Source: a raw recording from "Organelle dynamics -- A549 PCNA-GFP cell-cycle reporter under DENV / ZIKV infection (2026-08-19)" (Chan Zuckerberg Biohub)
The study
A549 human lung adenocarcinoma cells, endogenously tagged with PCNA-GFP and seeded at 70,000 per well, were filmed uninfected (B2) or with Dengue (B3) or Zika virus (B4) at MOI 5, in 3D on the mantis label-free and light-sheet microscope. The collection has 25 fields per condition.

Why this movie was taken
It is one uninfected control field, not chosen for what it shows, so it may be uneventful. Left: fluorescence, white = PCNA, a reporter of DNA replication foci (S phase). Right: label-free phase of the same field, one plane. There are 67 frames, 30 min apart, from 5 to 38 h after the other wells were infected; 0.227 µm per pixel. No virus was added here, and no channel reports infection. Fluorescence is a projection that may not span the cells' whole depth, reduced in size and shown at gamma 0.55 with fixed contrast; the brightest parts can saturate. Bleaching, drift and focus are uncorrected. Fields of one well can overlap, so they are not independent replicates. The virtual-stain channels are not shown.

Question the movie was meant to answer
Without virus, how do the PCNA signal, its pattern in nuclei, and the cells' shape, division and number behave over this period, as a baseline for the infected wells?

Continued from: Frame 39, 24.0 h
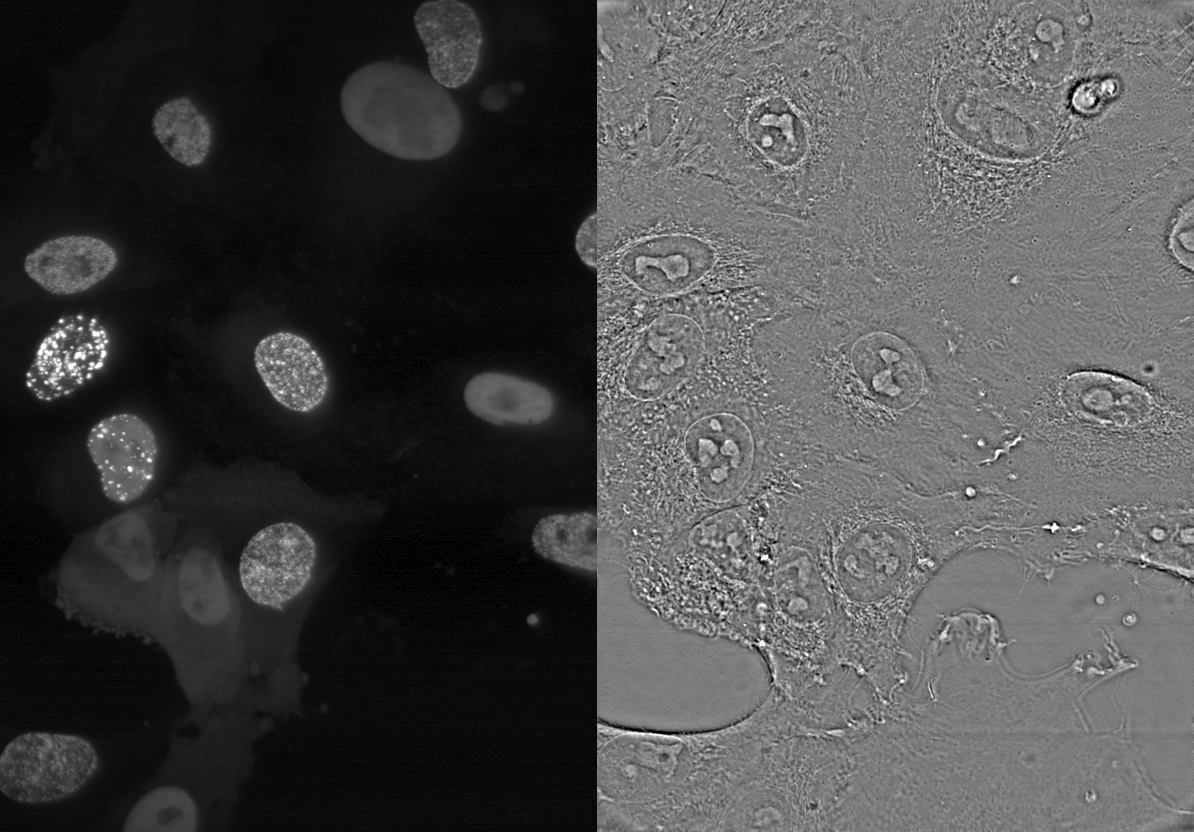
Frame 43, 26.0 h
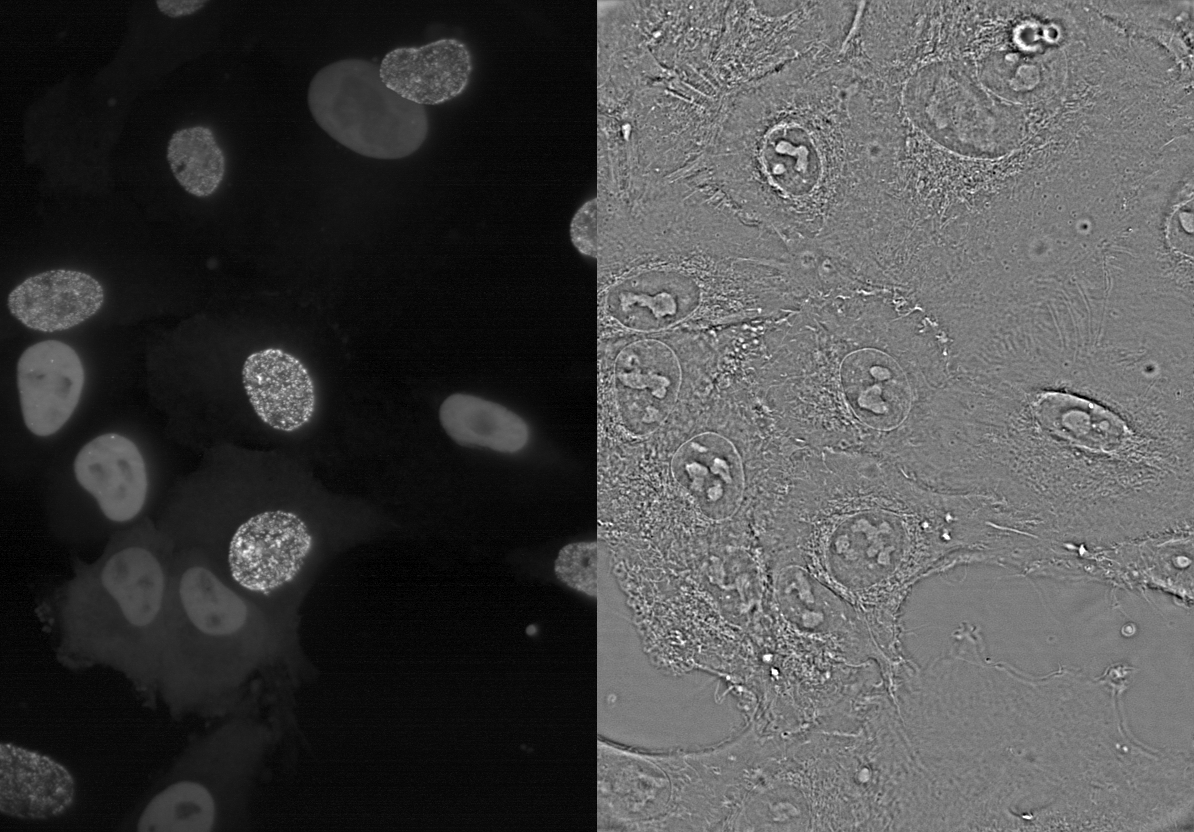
The second lower-left cell has finished bulk DNA replication. Its nucleus held crowded, large late-S foci on a dark background at 24.0 h, but by 24.5 h it had only pinprick dots in an even, refilled PCNA pool. Clamps were therefore released within about half an hour, ending an S phase of about 16 h. The bean-shaped neighbour lost most of its foci about half an hour earlier. Both nuclei keep a few fading dots, mainly at the rim, and intact nucleoli, which fits early G2.

The central nucleus is probably approaching mid S: its foci have become sharper and now line the nuclear edge, as they did in the lower-left pair. The elongated marginal nucleus has brighter internal clumps. The first upper-left daughter also has more rim dots, although its sister remains dim and finely granular.

The newest daughters' nuclei have grown brighter than their cytoplasm, consistent with continued PCNA import in G1. No cell divided. Two cells have stayed out of S throughout: the large, dim upper nucleus and the lone nucleus toward the right have both remained even since 5.0 h. Twenty-one hours without foci is far longer than the G1 of the daughters followed so far, so both may be in a prolonged or arrested gap phase.

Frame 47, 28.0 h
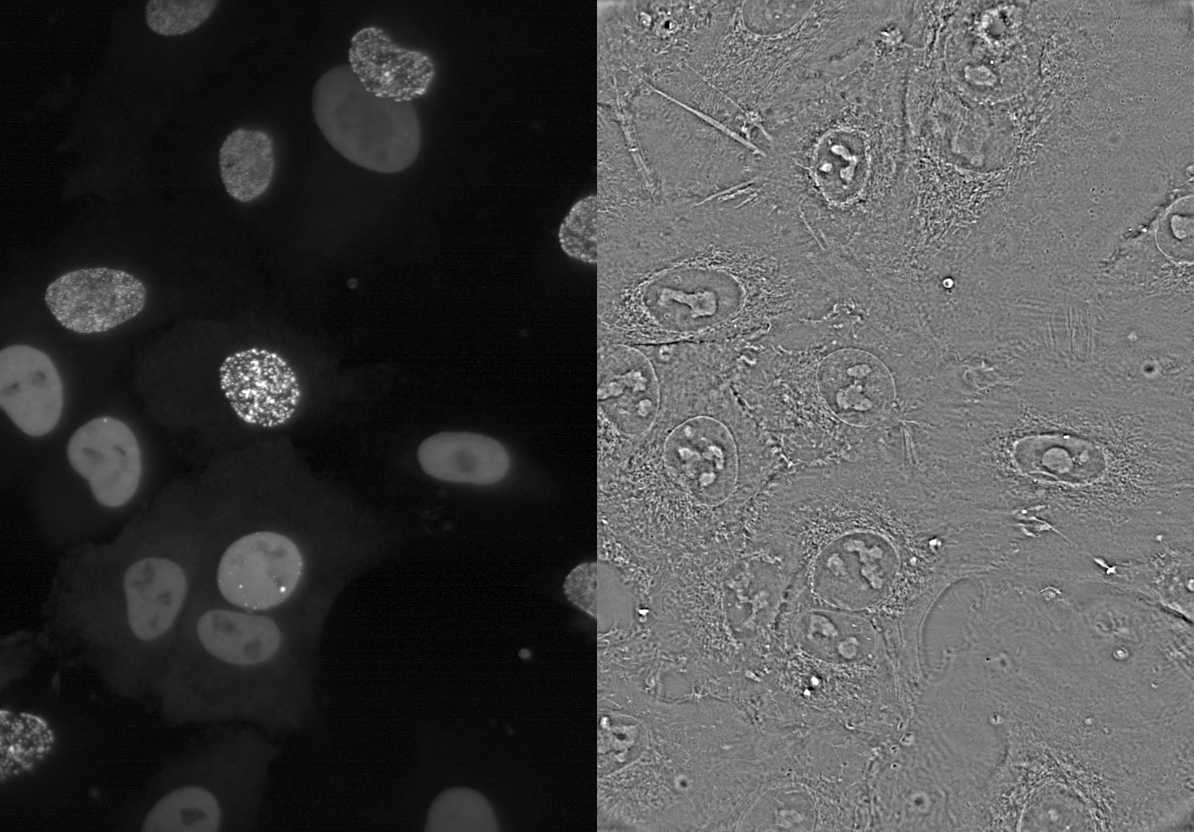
The elongated marginal cell has finished bulk DNA replication. Its PCNA foci became fewer and larger over a darkening background through 27.5 h. By 28.0 h its nucleus held an even, nucleolus-excluding pool with a few bright dots, so most clamps were released within half an hour, as in the lower-left pair. The central cell began S phase about two and a half hours earlier, yet is still loaded with coarsening foci against a dark background, probably in late S. Order of entry therefore does not fix order of exit: S phase lasted about 14 h in the marginal cell and has exceeded 16 h in the central one.

The nuclei at the lower-left edge and beside the large dim nucleus also have more distinct foci, suggesting progress through S. The lower-left pair remains smooth and unrounded, consistent with G2, and the newest daughters remain even and G1-like. Cells bordering the lower-left gap extended protrusions across it by 27.0–27.5 h, and it has nearly closed. No cell divided.

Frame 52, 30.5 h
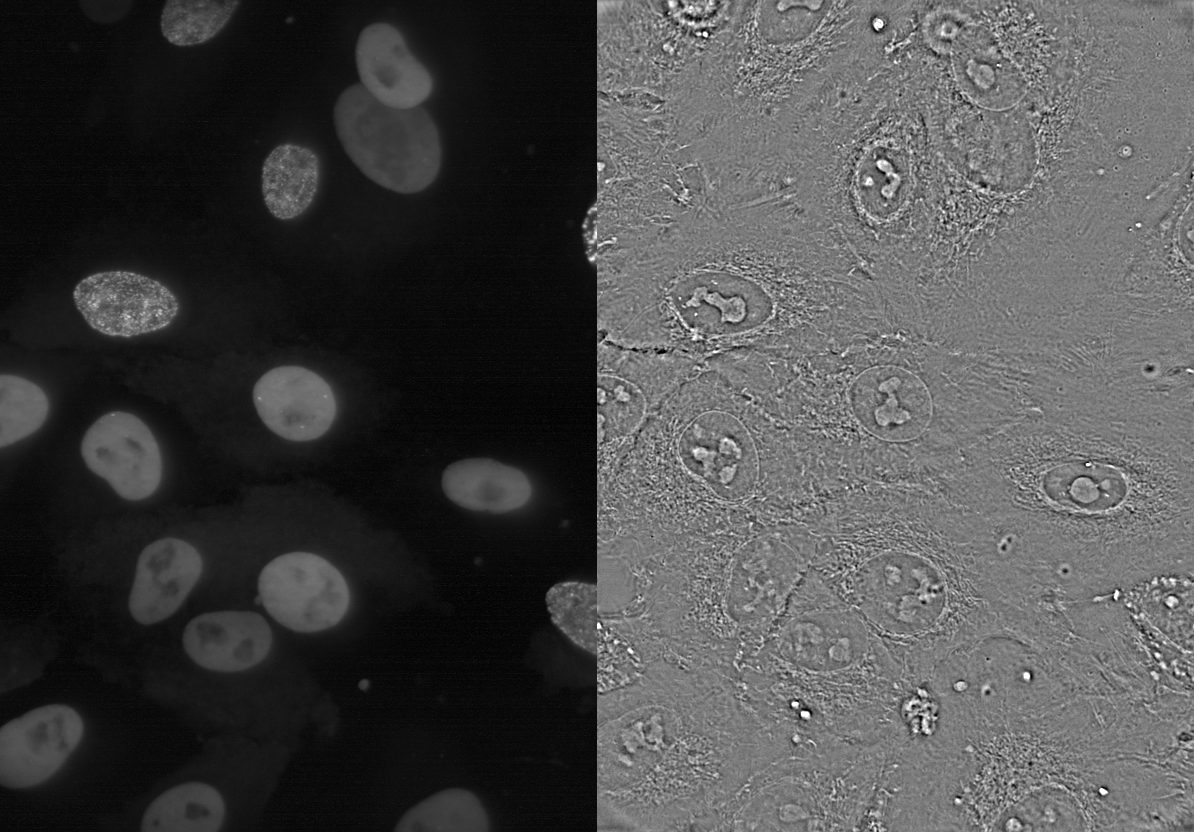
Three cells have finished bulk DNA replication within about an hour. In the central nucleus, PCNA gathered into fewer, larger foci over a darkening background through 29.5 h. By 30.0 h the even pool had refilled around scattered dots, and only a few faint ones remain now, so its S phase lasted about 18 h. The lower-left edge nucleus followed almost in step. The nucleus beside the large dim one still held sparse foci at 30.0 h and is smooth by 30.5 h. The long foci-merging phase and abrupt clearance again suggest that the last chromatin is copied in large clusters before clamps unload. This near-synchrony is probably coincidental.

The elongated marginal nucleus lost nearly all its residual dots by 28.5 h, whereas the bean-shaped nucleus retains a rim dot over six hours after bulk unloading; that dot may mark repair rather than replication. Its cell remains unrounded, consistent with a long G2. The first upper-left daughter now has sharper rim foci, suggesting mid S. Lamellae have spread across the gap below the sheet. No cell visibly divided.

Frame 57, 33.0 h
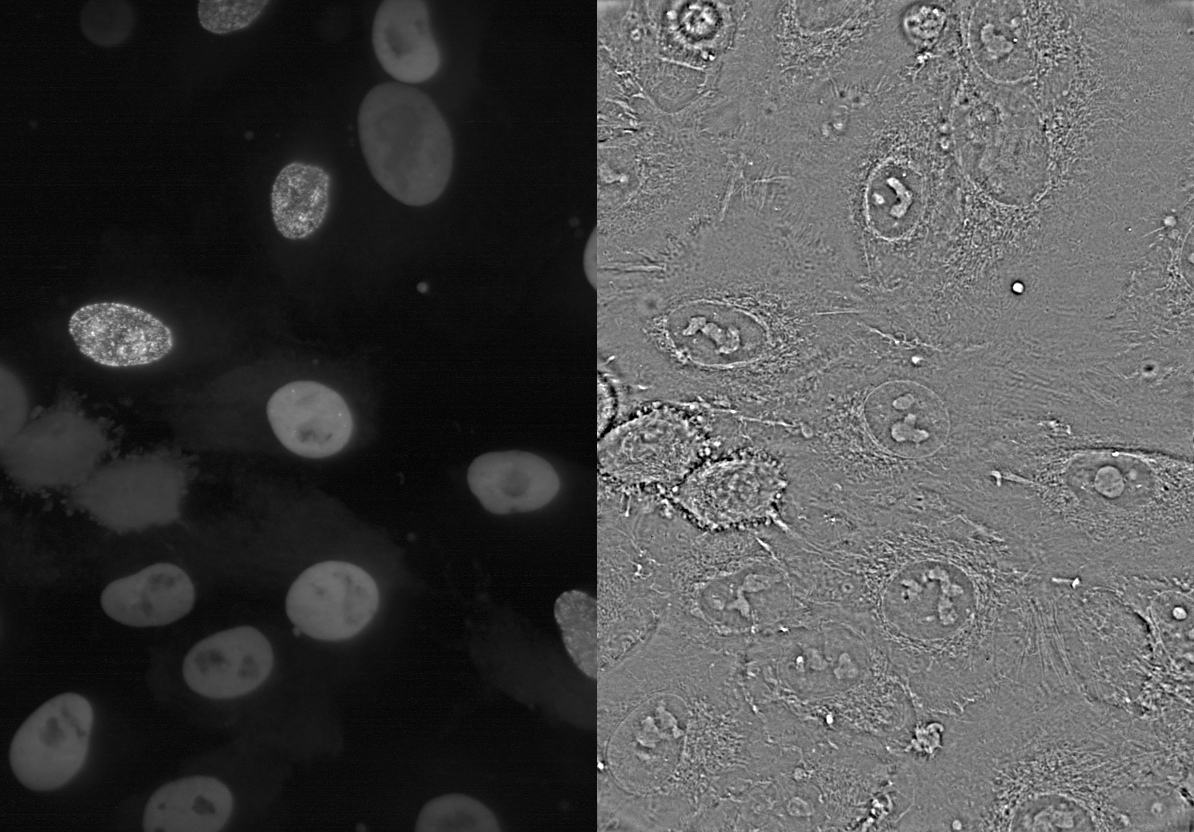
The bean-shaped cell has ended its long G2 by dividing, about eight hours after bulk clamp unloading. Its nucleus was intact at 31.5 h, its persistent rim dot last clear at 31.0 h. By 32.0 h the cell was spherical, with PCNA released through it and a faint darker band across the middle, probably the aligned chromosomes excluding PCNA. It had elongated by 32.5 h, as in anaphase, and by 33.0 h was two blebbing daughters, still without nuclear PCNA. Mitosis thus took at most about 1.5 h.

Its neighbour at the field edge, probably the other lower-left cell, dimmed and rounded by 32.5 h, so their half-hour stagger may have carried through G2.

The upper cell at the right margin lost its foci between 31.0 and 31.5 h, finishing bulk replication. Both upper-left daughters are still replicating: the first has crisp rim foci, and its dimmer sister now has coarser patches, suggesting mid S. The central nucleus keeps a few faint dots in apparent G2.

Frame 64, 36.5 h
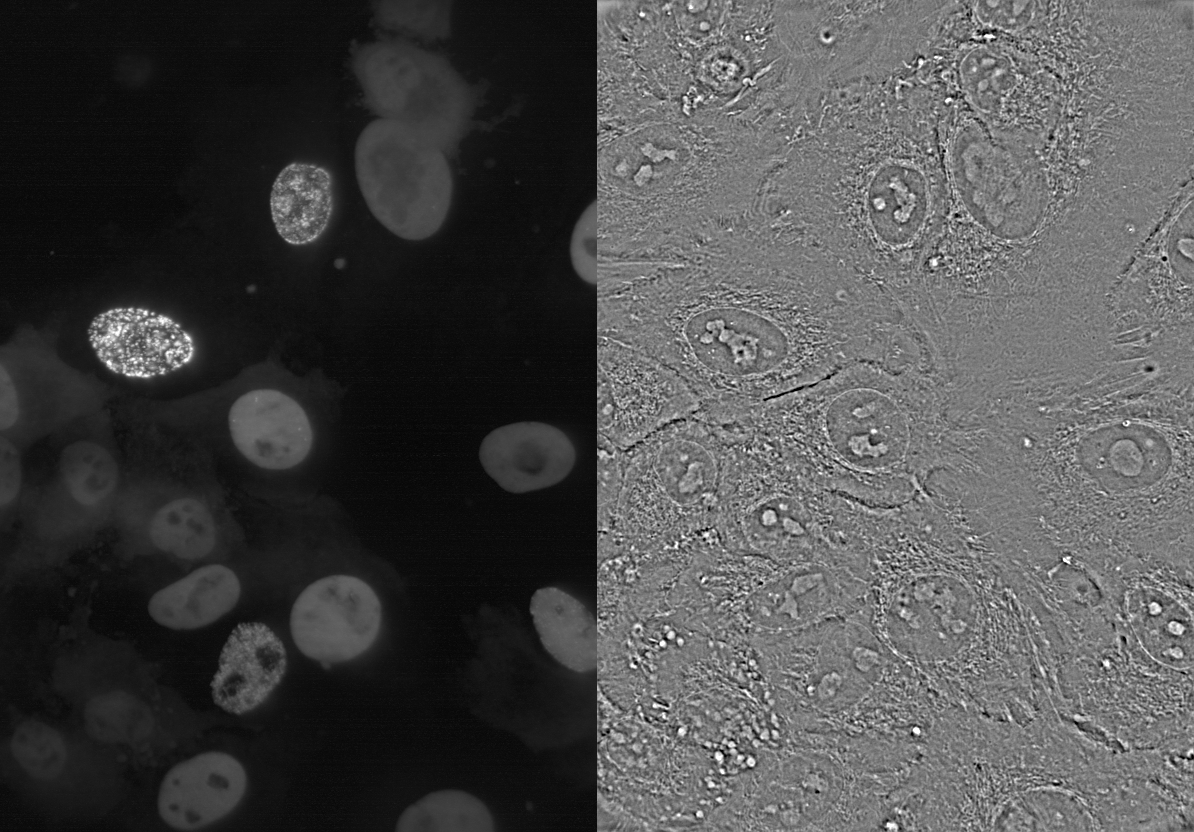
Two cells have divided, so the wave of cells that finished replication near 30 h is now reaching mitosis. The cell beside the large dim nucleus had an intact nucleus at 34.0 h, was round by 34.5 h with PCNA dispersed except for a dark central band, and by 35.0 h was a blebbing body with a second daughter at the field edge. The lower-left edge cell was spherical at 35.5 h, with a central band that excludes PCNA and is probably its metaphase plate; by 36.0 h it had split. Each went from intact nucleus to daughters within about an hour, after an apparent G2 of about four and five and a half hours.

The bean-shaped cell's daughters have flattened, re-formed nucleoli and slowly regained nuclear PCNA, as expected in early G1. A small round body with faint PCNA, only about half the diameter of the mitotic cells, stayed spherical at the upper-left edge until 35.0 h and then shrank, so it was probably dying.

One daughter of the oval cell entered S phase, granular at 34.0 h and densely speckled by 34.5 h, after about 12 h of G1. Its sister remains smooth, another pair out of step. The right-margin nucleus lost most of its foci gradually between 32.5 and 34.0 h, after about 13 h of S, without the large late clusters seen elsewhere. The first upper-left daughter's foci are brighter and larger, suggesting late S. The central nucleus remains G2-like.

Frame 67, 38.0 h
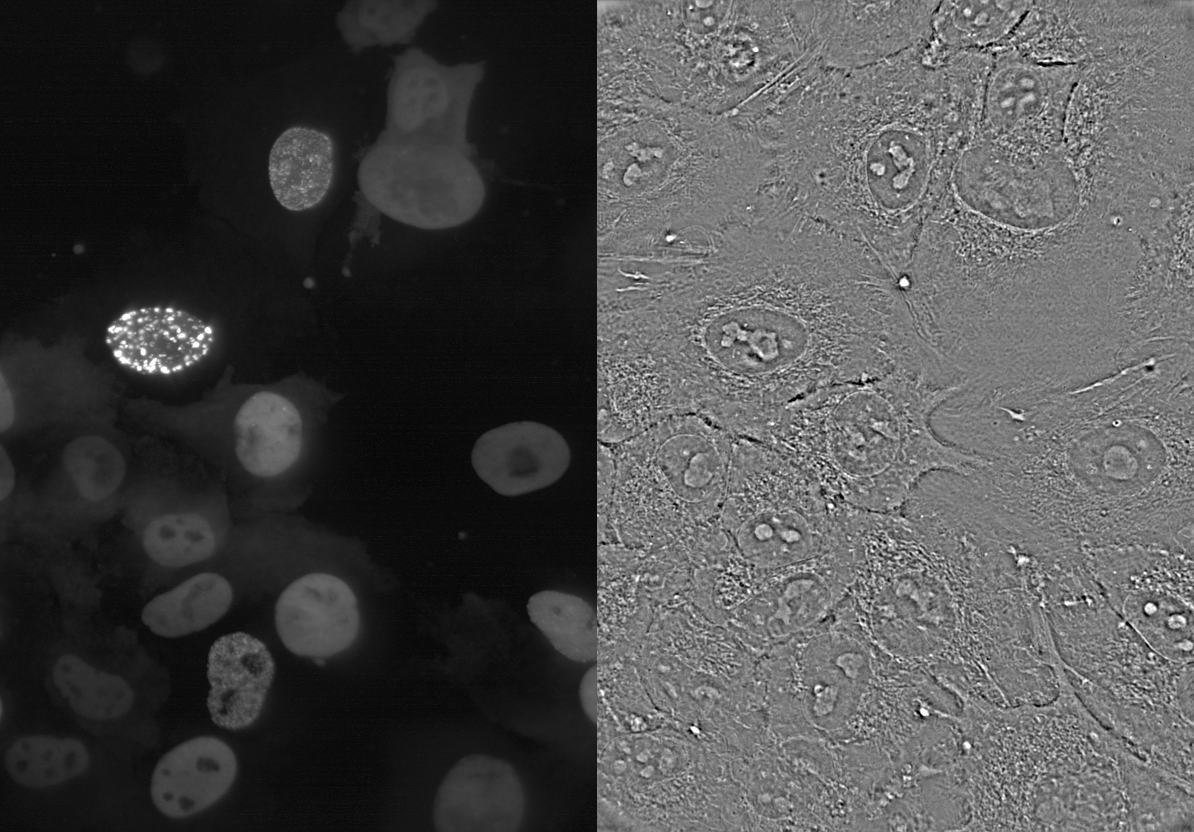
The first upper-left daughter is in late S, about 17 h after it began replicating. Its PCNA has gathered into fewer, larger, brighter foci along the rim and inside, over a darkening background, the pattern that preceded abrupt clamp unloading in earlier cells; that release has not come by the last frame. Its sister, which started half an hour later, instead lost its coarse patches to finer foci with a thin rim. It lags well behind, so its earlier patches did not establish mid S, and near-synchronous entry does not fix pace.

The cell beside the large dim nucleus is re-spreading after mitosis: PCNA is becoming more nuclear around re-formed nucleoli. A ruffled, PCNA-containing process emerging past the large nucleus is probably its lamella, and its spreading may be deforming that nucleus. The lower-left edge cell's daughters have also flattened, with clearer nuclei.

The central nucleus still holds its PCNA after eight hours of apparent G2, but since 37.0 h its nucleoli have broken up in phase and its PCNA has become mottled, so it is probably in prophase. The elongated marginal nucleus is still smooth ten hours after its foci cleared, the longest apparent G2 here, and may be delayed or arrested. The lone nucleus toward the right has gone all 33 h without foci or rounding, and its PCNA has fallen by about half since 32.5 h, which fits leaving the cycle, although flattening or focus could also dim it. No cell divided. The uninfected baseline remains proliferating and asynchronous, with a few cells that do not visibly advance.

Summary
These A549 cells cycle out of step, with PCNA tracking each one. PCNA fills G1 and G2 nuclei evenly, gathers into foci as DNA replicates, and spreads through the cell when the nuclear envelope breaks down at mitosis, excluded only from the chromosomes. In the best-followed nuclei, foci were coarse or patchy within about an hour of S entry, became finer over the next few hours, lined the nuclear rim in mid S, then became few, large and bright. Most then vanished within about half an hour, probably as clamps unloaded; one nucleus at the right margin instead faded over about 1.5 h. Timed S phases lasted about 17 h (7–24 h), 16 h (8.5–24.5 h), 18 h (12–30 h), 14 h (14–28 h) and 13 h (21–34 h). G1 ranged from about 6 to at least 16 h, and apparent G2 from three hours to at least ten. I saw seven clear divisions, completed by about 5.5, 8, 13.5, 22, 33, 35 and 36 h, plus two probable ones at the field edge. Cells rounded on retraction fibres, divided within about 1–2 h of losing an intact nucleus, blebbed, re-spread and slowly reimported PCNA. Lamellae also spread over open substrate. Two refractile bodies looked like dying cells.

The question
Partly answered. Without virus, PCNA cycles between even, focal and dispersed states, and cells mostly stay flat, rounding briefly to divide. The 5.0, 24.0 and 38.0 h frames show mixed stages, 13.0 h shows mitosis, and 24.0 to 30.5 h shows S-phase nuclei becoming even. Visible cells rose from about nine to about twenty, but the field shifted and cells crossed its edges, so this overstates growth from division alone. No cell was followed from one division to the next; two were followed from birth, through S, for 30 h or more without dividing again. Without a DNA or G2 marker, G1 and G2 are inferred from history, and uncorrected intensity cannot quantify PCNA levels. Three other uninfected fields of this well, which may overlap, gave similar S phases, but one well cannot establish variation between wells or any viral effect.

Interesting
1. S phase lasted 13–18 h, and eight complete S phases in three other uninfected fields lasted about 13–19 h, against means of 7.6–10.1 h in three other human lines timed with PCNA [PMC6423720]. Replication stress from light or the tag could slow forks; slow cycling may also be normal for this line and culture. The durations are fairly sure, the cause is not. Vary light dose and compare EdU pulses in untagged, unfilmed cells.

2. Sisters diverged. The marginal cell's daughters entered S about seven hours apart; of the oval cell's daughters only one entered, at about 34 h. The upper-left pair entered within half an hour, yet at 38.0 h one had large late-S foci and the other fine foci. In other human lines, sisters' phase durations correlate strongly [PMC6423720]. Unequal inheritance of damage or CDK inhibitors could explain this; about 21% of A549 cells in another study lowered CDK2 activity on leaving mitosis [PMC11876327]. Divergence is fairly sure, though only three pairs were seen. Track many pairs with CDK2 and p21 reporters.

3. Some cells did not advance. The lone nucleus toward the right stayed even for all 33 h, and the large, dim upper nucleus showed no foci whenever it was visible; the elongated marginal cell stayed G2-like for its last ten hours. They may be quiescent, senescent, polyploid or G2-arrested, although low PCNA or focus could hide replication in the dim one. I am fairly sure the lone cell did not replicate, moderately sure of the dim one, and have low confidence in the reasons. Test DNA content, EdU, p21, cyclin B1 and senescence-associated β-galactosidase.

